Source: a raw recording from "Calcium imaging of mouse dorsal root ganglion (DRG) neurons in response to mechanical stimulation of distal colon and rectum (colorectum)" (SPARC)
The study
The authors keep mouse dorsal root ganglia (DRG) alive ex vivo, still connected to the colorectum, and record sensory neurons while the colorectum is stimulated mechanically (distension, fluid flow along the lining) and then chemically. They want to characterise colorectal afferents and locate them among ganglia.

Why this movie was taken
It is one of many recordings covering different ganglia, mice and stimuli, and was not chosen for what it shows. This is the L1 DRG of a male mouse, 18.1 weeks, zymosan group (treatment not detailed). VGLUT2 sensory neurons express GCaMP6f, brighter when calcium rises; only a small share of them serve the colon. From the file name, the stimulus is probably graded distension, 15 to 60 mmHg; onset times are not recorded. "Lyr1" is unexplained, possibly a focal layer. Top panel: widefield fluorescence, reduced in size. Bottom panel: same field, aligned, each spot's rise over its baseline relative to its surroundings (black none, white 4%), lightly smoothed. It hides field-wide changes; focus shifts, movement or debris can light it up, and rings or crescents are probably dust. 175 frames over about 35 s, one in 12 of 2100 kept, so brief events can be missed. Scale unknown.

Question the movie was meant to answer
Do any neurons in this ganglion change their calcium signal during the recording, and if so which ones, when and for how long?

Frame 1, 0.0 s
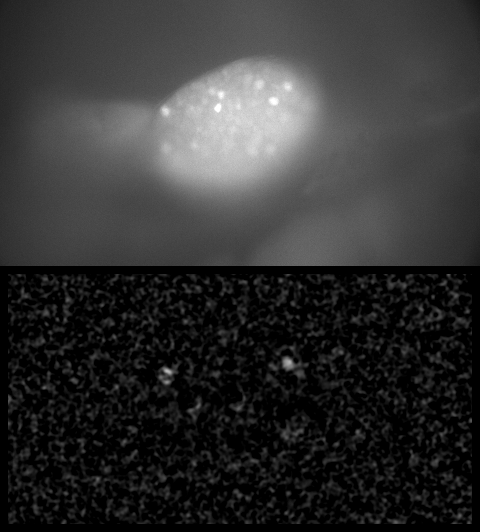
The L1 dorsal root ganglion holds the cell bodies of sensory neurons whose axons run out to peripheral tissue and centrally to the spinal cord. It appears here as a compact oval, with a nerve or root leaving one end. When a stimulus opens mechanically gated channels in a nerve ending, action potentials travel along the axon. Those that invade the soma open voltage-gated calcium channels, and GCaMP6f in the VGLUT2 neurons brightens. Calcium usually rises quickly and clears more slowly, so the reporter gives a smoothed record of firing. The experiment probably asks which few somata respond as the colorectum is stretched.

At the start, most neurons form a dim, blurred mosaic, while a handful stand out. Their steady brightness could reflect high resting calcium, strong GCaMP expression or poor health, so it is not evidence of firing. Two spots already sit above baseline: the bright soma at the ganglion's edge beside the nerve, and a compact spot among the bright somata toward the opposite end. The second may be a neuron with elevated calcium, perhaps spontaneously active. The first is patchy, so slight movement of a bright cell is as likely. One frame cannot show whether either is rising or decaying, and no broader response is evident.

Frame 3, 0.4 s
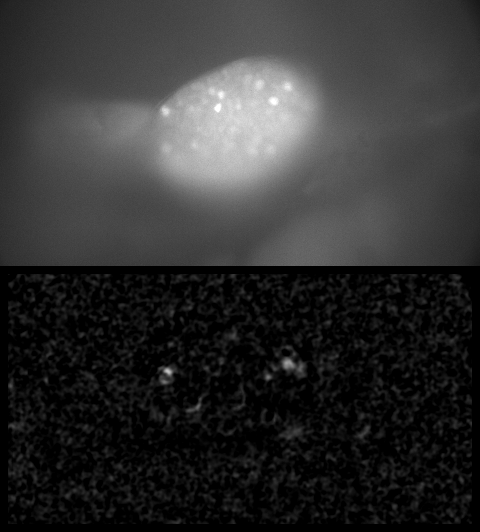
No neuron clearly begins or ends a calcium response over these 0.4 s. The two sites already above baseline hold roughly steady, which rules out a rapid flicker but not a slow decay, since calcium clearance from a DRG soma, which has little membrane for its volume, often takes seconds.

The site among the bright somata remains the better candidate for a neuron with raised calcium. It lies beside the bright cell near the ganglion's far edge rather than on it, so it may be a dimmer neighbour whose own glow is lost in the out-of-focus haze. A faint ring now outlines that bright cell, however, so a small focus or position shift could contribute here too. The soma by the nerve still lights up unevenly, as a rim with a brighter cap; calcium spreading through a cell body should fill it more evenly, so movement remains likely. There is no sign yet of a distension-evoked volley reaching additional neurons.

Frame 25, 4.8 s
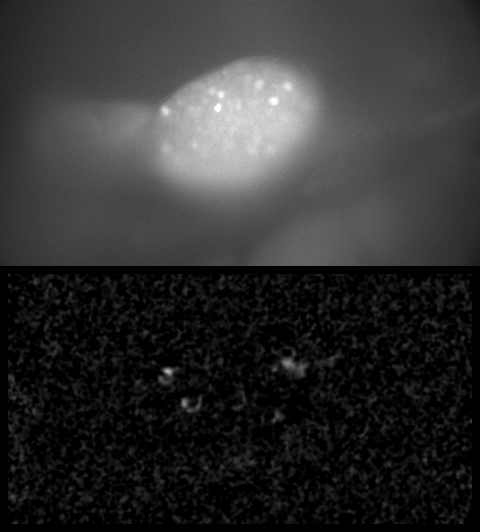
One neuron below the nerve-end soma probably begins to fill with calcium over these 4.4 s, and another in the lower half seems to fire briefly; no broader volley recruits other cells. Below the nerve-end soma, a compact spot about as wide as a bright soma appears after about 1 s at one end of a thin open arc and strengthens to 4.8 s. The arc hardly changes meanwhile and the ganglion lies still, so the arc is probably dust but the spot is not explained by movement. Repeated spikes could build it up: in DRG somata GCaMP6f usually returns to baseline in 1 to 2 s, and transients start to sum above about 0.5 Hz (PMC6513768).

Beside a dim soma in the lower half, a compact signal climbs by about 1.6% within roughly 1 s, is clearest near 4.0 s and is weaker by 4.8 s. A short burst of spikes in a dimmer, overlapping cell fits this, although a faint crescent lies close by.

The candidate near the far edge stays above baseline, its core dimming slightly, as in slow clearance or sustained low-rate firing. A fainter neighbouring signal suggests two overlapping somata, and a small satellite spot nearer the ganglion's middle fades. The nerve-end soma keeps its uneven cap, again favouring movement.

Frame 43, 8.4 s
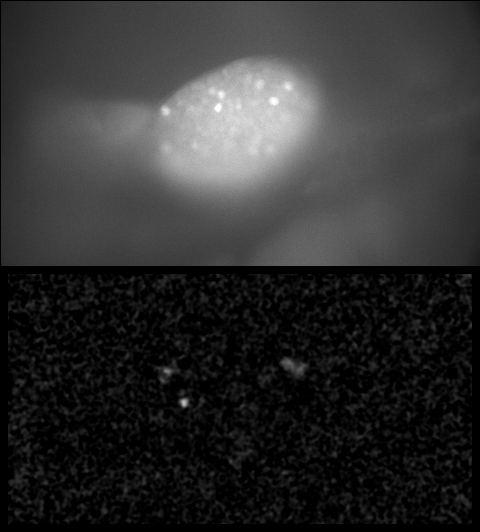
The neuron below the nerve-end soma reaches and holds its raised calcium in this interval, while no volley reaches the rest of the ganglion. Its compact, filled spot brightens until about 5.2 s and then stays high to 8.4 s. With transients in DRG somata usually over in 1 to 2 s (PMC6513768), a plateau this long needs continued spiking. The open arc beside it behaves differently: it fades from about 6 s, when the ganglion starts to shift very slightly, and is nearly gone by 8.4 s. That parts a dust outline that follows the tissue's position from a spot that was already rising while the tissue lay still. No distinct cell body shows there in the fluorescence view, so the cell is probably dim or lies deeper.

The candidate pair near the far edge stays above baseline, its core dimming further toward its neighbour's level, compatible with slow calcium clearance. The nerve-end soma's cap weakens without filling the cell, again favouring movement. The spot beside the dim soma in the lower half falls back to a weak, flickering level, as after a short burst.

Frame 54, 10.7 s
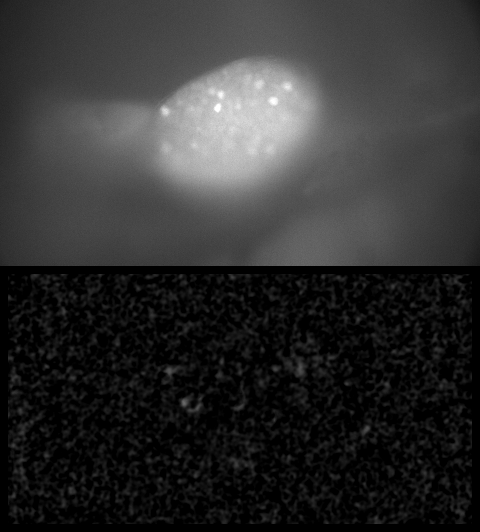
Two neurons lose their calcium signal here, and none starts a convincing response. The spot below the nerve-end soma falls by about 2% between 8.4 and 9.7 s, while the ganglion is held in one slightly displaced position, so movement does not explain the loss; a neuron that stops firing and clears its calcium within 1 to 2 s would. The brighter core of the far-edge pair also fades, gradually from about 8 s to 10.7 s, but its fainter neighbour keeps its level. Two overlapping cells with separate time courses fit this better than a shared focus change. A satellite spot near them brightens from about 8.9 s, peaks near 9.3 s and is gone by about 10.5 s, a possible brief transient close to a bright soma's margin.

The ganglion springs back at 10.3 to 10.5 s, and the open arc below the nerve-end soma and a twin farther in return with it, as dust outlines should. That displacement began near 6 s and lasted about 4.5 s. This preparation is usually distended in 5 s steps (PMC6513768), so it may mark the first step pulling on the nerve. If so, the neuron below the nerve-end soma was active beforehand and fell quiet during it, which does not look distension-driven.

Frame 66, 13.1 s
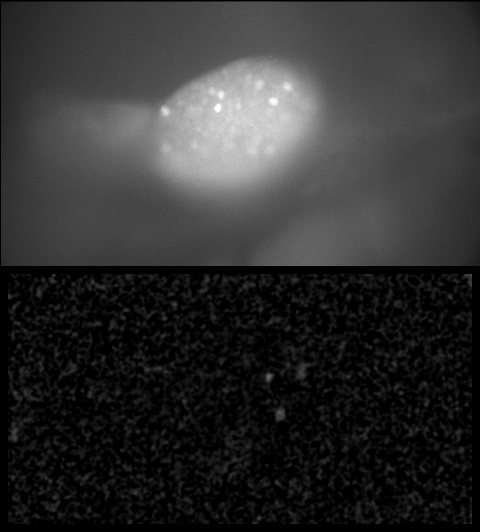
One neuron in the lower half of the ganglion probably raises its calcium again. A compact signal absent at 10.7 s appears by 11.1 s, weakens around 12 s, and is stronger again from 12.5 to 13.1 s. It lies where the brief event near 4 s was, so the same cell may be firing in short bursts, each adding calcium before the last is cleared. The rise of about 1.2% by 12.5 s comes while the ganglion lies at rest, which argues against movement. The signal sits beside the dim soma rather than filling it, so the active cell is probably a dimmer neighbour.

From about 12.7 s the whole ganglion shifts again, further than before. The spot and arc below the nerve-end soma, which had been fading slowly, vanish together with what remained of that soma's cap, so displacement explains that abrupt loss. A spot at the margin of a bright soma, faintly present since about 11 s, brightens at the same time and cannot be separated from the shift. If these pulls mark distension steps, the lower-half neuron started well over a second before this one. The far-edge pair's fainter member persists, and no broad volley appears.

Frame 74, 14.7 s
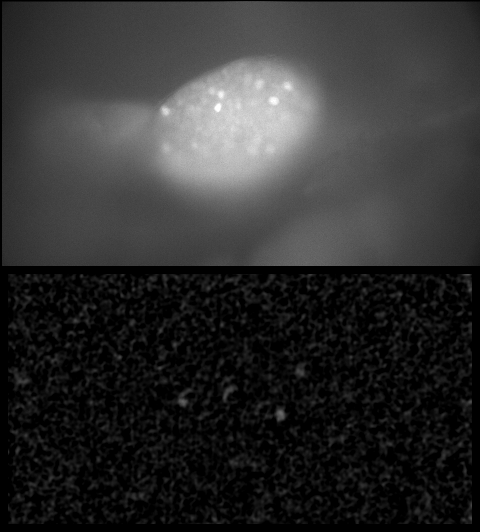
The neuron candidate in the lower half of the ganglion keeps its raised calcium throughout these 1.6 s, dipping slightly around 14 s and ending a little brighter than it began. The signal has looked continuous since 12.7 s, so sustained low-rate firing, with calcium entry balancing clearance, fits better than separate bursts. The ganglion is held displaced all this time, possibly by a distension step, but the signal began before the displacement, so a stretch need not have started it. The rise is still small and sits beside the dim soma, perhaps in an overlapping cell.

The neuron below the nerve-end soma may be active again: its compact spot returns by 14.5 s in the same place as before, while the tissue is held nearly still. The thin arcs beside it and farther in have switched to their opposite sides, as dust outlines do when the tissue lies in a new position, and they stay nearly constant. The spot at the margin of the bright soma fades by 14.5 s; a brief transient and a focus effect both remain possible. The far-edge pair's remaining member stays faint, and no additional neurons are recruited.

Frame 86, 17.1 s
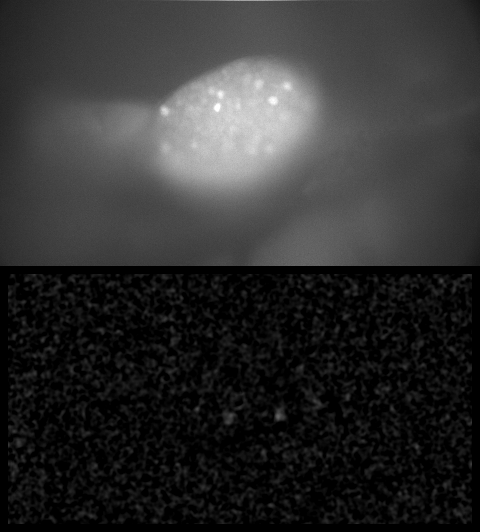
The lower-half neuron takes up more calcium and then begins to clear it. Its compact signal climbs by about 1.7% within a second while the ganglion is held in one displaced position, is strongest around 15.1 to 15.5 s, then declines gradually and is still above baseline at 17.1 s. A burst of firing that then slackens would produce this fast rise and slower fall. The signal has lasted about 6 s, while its size and place show no tie to the tissue's movement, so it is the strongest candidate in this part of the ganglion. The neuron below the nerve-end soma shows a smaller rise that peaks near 15 s and fades by 16.3 s.

The ganglion returns to its resting position at 17.1 s, about 4.4 s after this second displacement began. Its length and larger size than the first would suit a second, stronger distension step. The lower-half signal peaks in mid-step, but it started before the step and wanes during it.

A second spot appears at 17.1 s among dim somata nearer the nerve end. It could be a newly active neuron, but it arrives with the return movement and is seen only once so far. The far-edge pair sinks almost to background, and no broad volley appears.

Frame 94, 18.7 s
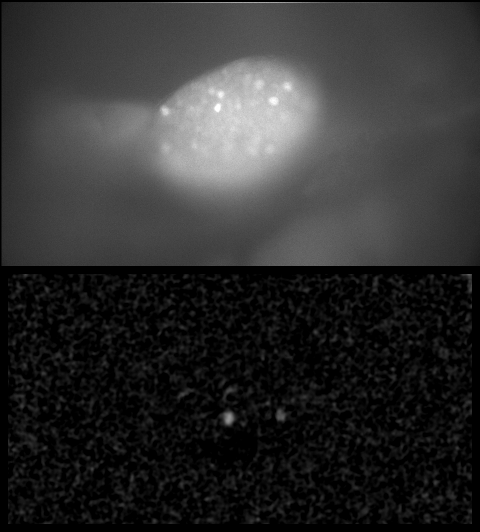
A second neuron in the lower half of the ganglion, nearer the nerve end, is accumulating calcium. Its spot, first seen at 17.1 s, overtakes the earlier candidate within about 0.4 s and climbs to a peak near 18.5 s, becoming compact, filled and soma-sized. Much of this rise comes between 17.1 and 18.1 s, when the ganglion is at or close to rest. It then keeps its place and brightness as the tissue is pulled aside again at about 18.3 to 18.7 s, when the dust arcs jump to their opposite sides. A signal that stays with the tissue while dust moves is best explained by a cell. Such a gradual rise fits repeated spikes adding calcium faster than the soma clears it better than a single spike. No distinct soma stands out there in the fluorescence view, so the cell is probably dim or lies out of focus; the dark patch beside it may come from comparison with its own brightening.

The earlier candidate dims slightly, then holds above baseline, so it probably still fires at a low rate. The two differ in timing, as separately active neurons would. The new response starts as the second pull ends and before the third begins, so it does not follow the onset of a step. No broad volley appears.

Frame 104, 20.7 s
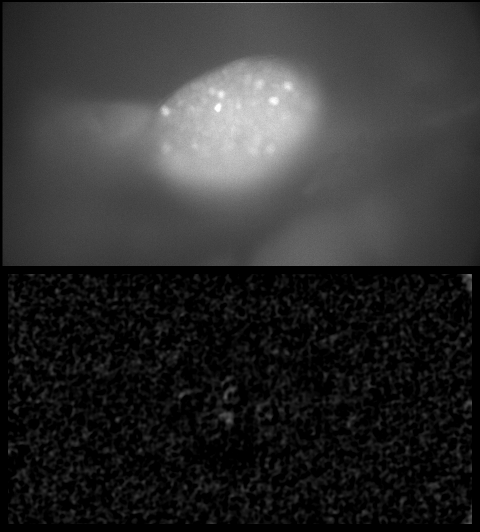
Both lower-half neurons lose their signal, as they would when firing stops and their somata clear calcium. The earlier one weakens by 19.1 s and is close to background by 19.7 s, ending a response that had lasted about 8 s. Its fall does not support the continued low-rate firing I suggested at 18.7 s. The one nearer the nerve end declines more gradually, to about half its peak at 20.7 s. A rise over about 1.6 s followed by a fall over about 2 s suits GCaMP6f after a short spike train; in other DRG recordings the reporter usually returns to baseline in 1 to 2 s (PMC6513768).

Displacement explains little of this. The ganglion was pulled aside by about 18.9 s and is then held almost still, so most of the nerve-end neuron's fall happens without movement, while ordinary tissue around it changes little. The arc just above it grows clearer with the new position, as dust does, and a faint curved tail near the fading spot probably belongs to the same outline. If this third pull is another distension step, both neurons are falling quiet while the gut is stretched. No other neurons are recruited.

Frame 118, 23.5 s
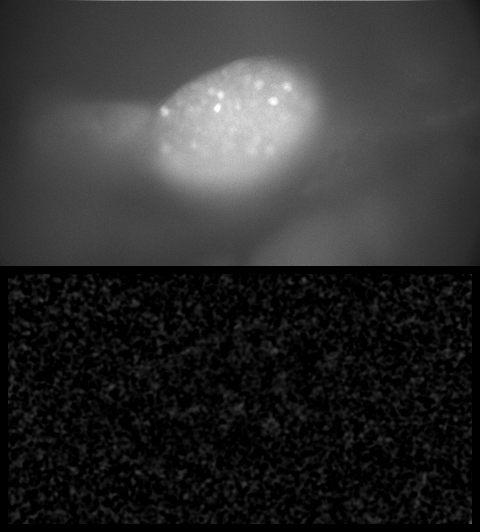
No neuron starts a convincing calcium response here, and the nerve-end neuron finishes losing its signal. Its compact spot is weak by 21.1 s, about 2.5 s after its peak, as expected when a soma clears calcium after firing. The faint fragments left behind stay with the displaced position of the tissue and go when it returns, so they are probably artefact rather than residual calcium.

A small open ring also forms around the dim soma of the lower half, with a faint core inside it near 23 s. A neuron filling with calcium should brighten through its cell body, whereas a ring around a visible soma suggests that the held displacement has slightly refocused that cell's outline. At 23.5 s the ganglion springs back, and the ring and arcs vanish together within 0.4 s, confirming that they report position.

This third pull lasted about 5 s and reached further than the first two. A second distension recording of this ganglion moves on almost the same schedule, while recordings with fluid flow lack this pattern, so the pulls very probably mark graded distension steps. No neuron turns on during this one. The bright somata keep nearly steady signals, and no distension-evoked volley appears.

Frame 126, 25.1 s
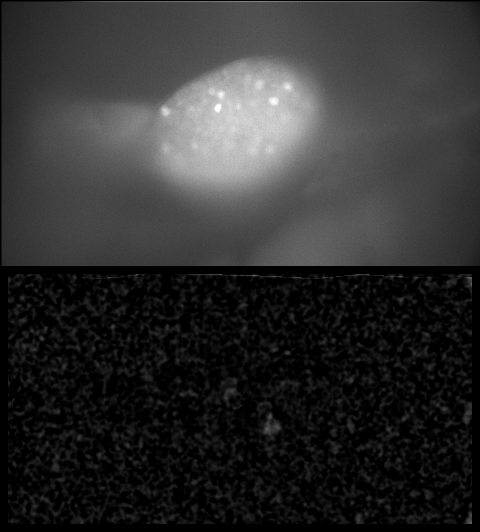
A neuron in the lower half of the ganglion, toward the far edge, is probably gaining calcium. A compact, filled signal grows beside the dim soma there, from a faint patch at 23.5 s to a peak near 24.5 s, and holds until about 24.9 s. The ganglion is at rest throughout this growth, which argues against displacement. A rise over roughly 1 s fits a short spike train adding calcium faster than the soma clears it; a single spike should produce a quicker step. The signal lies on another side of the dim soma from the earlier lower-half candidate, about one and a half soma widths away, so a different cell is probably firing rather than the same one again.

The arcs nearer the nerve end are back in their resting position from 23.7 s and weaken slightly as the spot grows, so they do not follow it. At 25.1 s the ganglion starts to shift again, the arcs vanish and a diffuse patch appears nearer mid-ganglion, probably from displacement. The spot survives but becomes slightly dimmer and irregular. If the pulls are distension steps, this neuron became active in the pause after the third one, not at a step's onset. The bright somata stay nearly steady and no broad volley appears.

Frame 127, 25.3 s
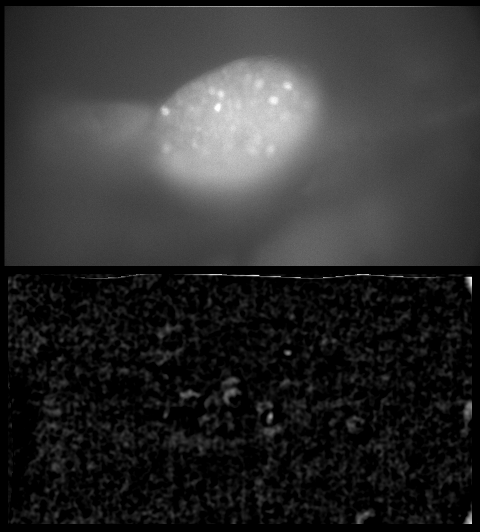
The ganglion is pulled as a whole toward its nerve end, and no neuron shows a believable new calcium response. Within 0.2 s it shifts by about three quarters of a soma width from rest, roughly twice as far as in any earlier pull. This is the fourth pull, each larger than the last, so it probably marks the strongest distension step, tugging on the nerve that ties the ganglion to the colorectum. Crescents sharpen around mid-ganglion and toward the nerve end, and similar curved patches appear well outside the ganglion, where there are no somata to fire. Signals arising together inside and outside the tissue point to displaced dust, not a distension-evoked volley.

The lower-half candidate changes from a filled patch beside the dim soma to a small bright core over that soma, with a dark gap and fragments around it. Calcium could not redistribute between cells like this, so the core is probably the dim soma brought into sharper focus by the shift, and the neighbour's signal is distorted underneath. Whether that neuron is still active cannot be read here. A small spot on the bright far-edge soma probably has the same cause as the core.

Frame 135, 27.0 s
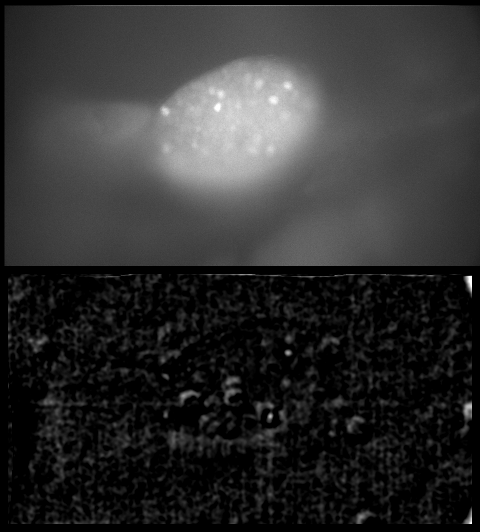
The ganglion is held in its displaced position rather than springing back, and no neuron starts a clearly separate calcium response. The crescents toward the nerve end and those outside the tissue stay in place for the whole 1.7 s, with a faint camera grid emerging, as expected if the tissue is held aside. The abrupt start, the steady hold and the three smaller pulls before it fit a sustained distension step tugging on the attached nerve much better than slow drift of the preparation.

Two signals now sit on somata: the narrow core over the dim lower-half soma, which changes little, and the spot on the bright far-edge soma, which becomes rounder and slightly brighter. After a single short spike train, calcium should begin to clear in this time, so real responses would need continued firing. Both appeared with the shift and hold as it holds, so sharper focus on those two cells is much likelier. The dark gap I cited at 25.3 s is weak evidence, since comparison with surroundings can itself darken the margin of a true rise. A colorectal afferent driven by this step should be brightening now, but none can be singled out.

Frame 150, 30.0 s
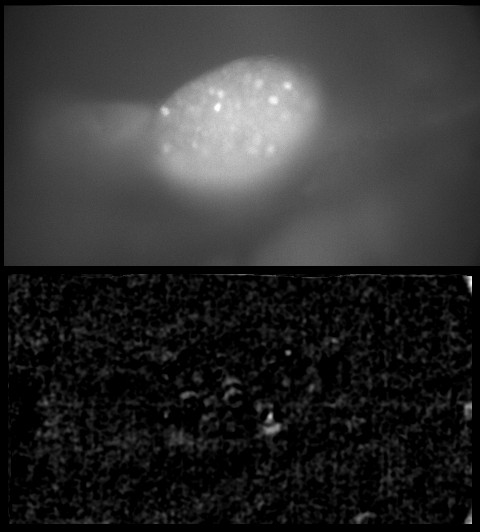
One neuron in the lower half of the ganglion is probably gaining calcium again. A patch just beside the dim soma brightens from about 27.4 s until roughly 29.0 s and persists at 30.0 s; it lies where a filled signal grew before the pull, at 24.5 s. A rise over about 1.5 s, then held, would fit renewed spiking with calcium entry balancing clearance. The crescents stay nearly constant during this growth and most weaken by 30.0 s, including one outside the tissue, so displacement alone does not explain it, although the ganglion does creep slightly farther from about 27.7 s.

The narrow core over the dim soma also brightens, but it arrived in one step with the displacement at 25.3 s, so it is mostly that soma's sharpened outline, perhaps with the neighbour's light added. The two stay separated rather than filling one cell body, as two adjacent cells would. The spot on the bright far-edge soma dims a little by 30.0 s as the artefacts weaken, which favours refocusing there. If the displacement marks the strongest distension step, this rise comes more than 2 s after its onset, later than a direct stretch response would usually start. The other bright somata hold nearly steady, and no distension-evoked volley is evident.

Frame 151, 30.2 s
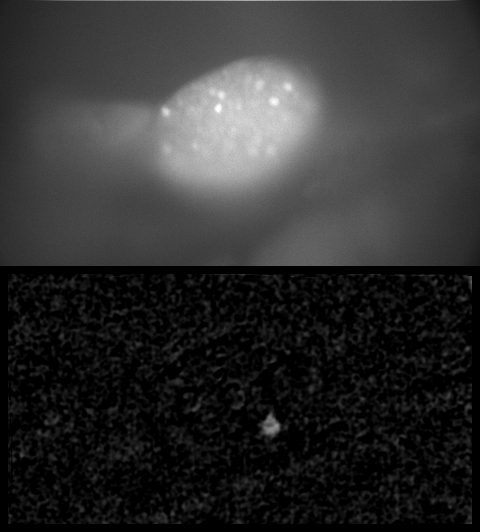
One neuron in the lower half of the ganglion now shows clearly raised calcium. As the tissue springs back within 0.2 s, the crescents inside and outside the ganglion, the camera grid, the narrow core over the dim soma and the spot on the bright far-edge soma nearly all vanish. This signal alone stays well above baseline, as one filled, roughly soma-sized patch centred just beside the dim soma and overlapping its margin. Calcium would not redistribute that fast, so the displacement had been distorting a rise already present, probably in a dimmer, overlapping cell. Continued firing since about 27.5 s could sustain it, because a transient in a DRG soma is usually over in 1 to 2 s (PMC6513768).

The pull lasted about 5 s, the length of one pressure step in this preparation (PMC6513768). It was the fourth and largest, and a second distension recording of the ganglion shows four pulls at almost the same times. The 60 mmHg step has therefore probably just ended, though pressure itself was not recorded. A neuron whose calcium stays high after release is not simply reporting stretch. No other neurons are recruited.

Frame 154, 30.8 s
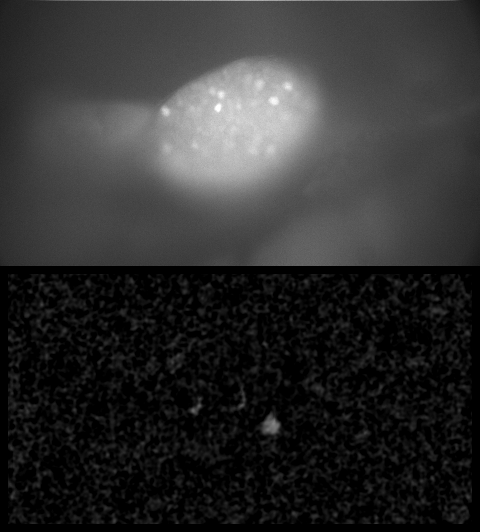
The candidate neuron in the lower half of the ganglion keeps its calcium raised over these 0.6 s, with no clear rise or decay. Its filled, roughly soma-sized signal stays beside the dim soma and changes little in shape. That fits low-rate firing replacing calcium as it is cleared. It also fits the start of a slow clearance after firing has stopped, because 0.6 s is short for a DRG soma.

The signal's independence from movement is a little better supported. The arc below the nerve-end soma and its twin farther into the ganglion return by 30.4 s and persist, as on earlier small shifts, yet the candidate barely changes. Those open, paired curves still look like displaced dust rather than neurons filling with calcium. A stationary local focus difference or a fixed speck at the candidate cannot be excluded. The bright somata stay steady and no other neuron is recruited, so there is still no sign of a distension-evoked volley.

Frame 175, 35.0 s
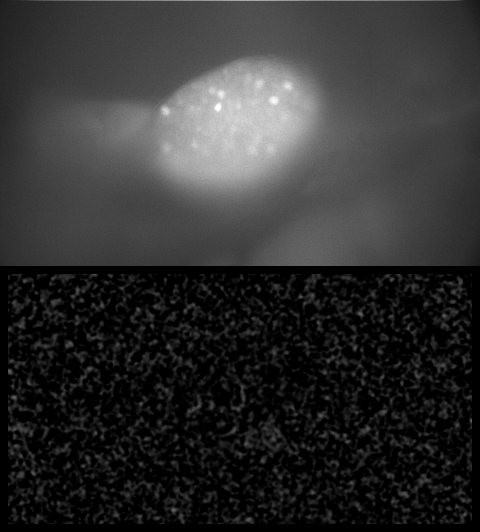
The lower-half neuron probably stops firing and clears its calcium before the recording ends. Its signal holds until about 32.6 s, is about a quarter weaker by 33.0 s, then falls to a diffuse patch at 34.2 s and is nearly lost at 35.0 s, where the background is noisier. The plateau needs continued spiking, and a fall over about 2 s is plausible for GCaMP6f in a soma. The ganglion rests in one position throughout, the paired arcs stay put to the end and the dim somata keep their sharpness closely, so movement and focus drift are unlikely causes. The signal does spread away from the soma as it fades, whereas a clearing cell should dim within its outline; a second, deeper cell or scattered light could add to this.

Overall, this neuron was raised from about 27.5 to 34 s, beginning late in the largest pull and outlasting it by more than 2 s. The four pulls on the ganglion probably mark the distension steps, but this cell does not follow them: it was already raised at 24.5 s, in the pause before the last pull, and showed nothing clear during the first two. Ongoing activity explains it at least as well as distension does. No broad volley was seen.

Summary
DRG neurons carry signals from peripheral endings toward the spinal cord. When spikes invade the soma, calcium enters through voltage-gated channels and GCaMP6f brightens, then dims as calcium is cleared. In this L1 ganglion a few somata stay bright, most stay dim, and a handful change by about 2 to 3%, at different times and with no broad volley.

Near the far edge, a soma raised at 0 s dims from about 8 s and is nearly lost by 12 s, while a fainter neighbour lasts to about 17 s. Below the nerve-end soma, a cell rises from about 1 s, holds from 5 to 8.4 s and falls by 9.7 s. In the lower half, one cell flashes near 4 s, then is raised from 11 to 19.7 s with a peak near 15 s. Another, nearer the nerve end, rises from 17.1 to 18.5 s and is largely gone by 21 s. A third, beside the dim soma, is raised near 24.5 s and from about 27.5 to 34 s. Meanwhile the ganglion is pulled aside and released four times, each time farther: at about 6 to 10.3, 12.7 to 17, 18.3 to 23.4 and 25.1 to 30.1 s.

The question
Yes, probably: about five neurons change their calcium, at the places and times above. Their main rises or falls happen while the tissue is still or held in one position and far exceed changes in the surrounding tissue, although the 24.5 s rise is modest. Two of the places, the far-edge one and the 11 to 19 s one, light up again in another recording of this ganglion, which supports real cells. The rings, arcs, the narrow core over the dim soma and the spot on the bright far-edge soma follow the displacement and are artefacts.

None of these neurons follows the pulls. If the pulls are distension steps, cells start before a step, in the pauses or late in a step, and some fall quiet during one. In lumbosacral ganglia, low-threshold afferents respond at all four pressures and high-threshold ones at 30 mmHg and above (PMC6513768); neither pattern is seen. So ongoing activity is likelier than a distension response, but brief, very small or field-wide changes, and changes hidden by the displacement, could be missed.

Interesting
1. The four pulls probably give the missing stimulus times. They last about 4 to 5 s, near the 5 s pressure steps used in this preparation (PMC6513768), and grow from about 0.15 to 0.75 of a soma width. Two other distension recordings of this ganglion also show four growing pulls, one at almost the same times, whereas flow recordings lack the pattern. The movement is certain; the link to pressure is inferred. Recording pressure alongside displacement, and repeating with the nerve slackened, would test it.

2. The lower-half region holds at least two active cells beside one dim soma: the signals of 11 to 19 s and 24 to 34 s lie about one and a half soma widths apart. Different cells taking turns for several seconds look like ongoing firing, perhaps promoted by zymosan; spontaneous calcium transients have been seen in L4 ganglia of mice with inflammatory pain (PMC11017743). An unstimulated recording, then lidocaine on the nerve, would show whether the activity comes from the gut.

3. A few somata stay bright without clear responses. This could mean strong GCaMP6f expression, high resting calcium or poor health; the brightest one is clipped in the view, so a small rise there would be hidden. Ratiometric calcium imaging, a viability dye and a depolarising potassium challenge would distinguish these.

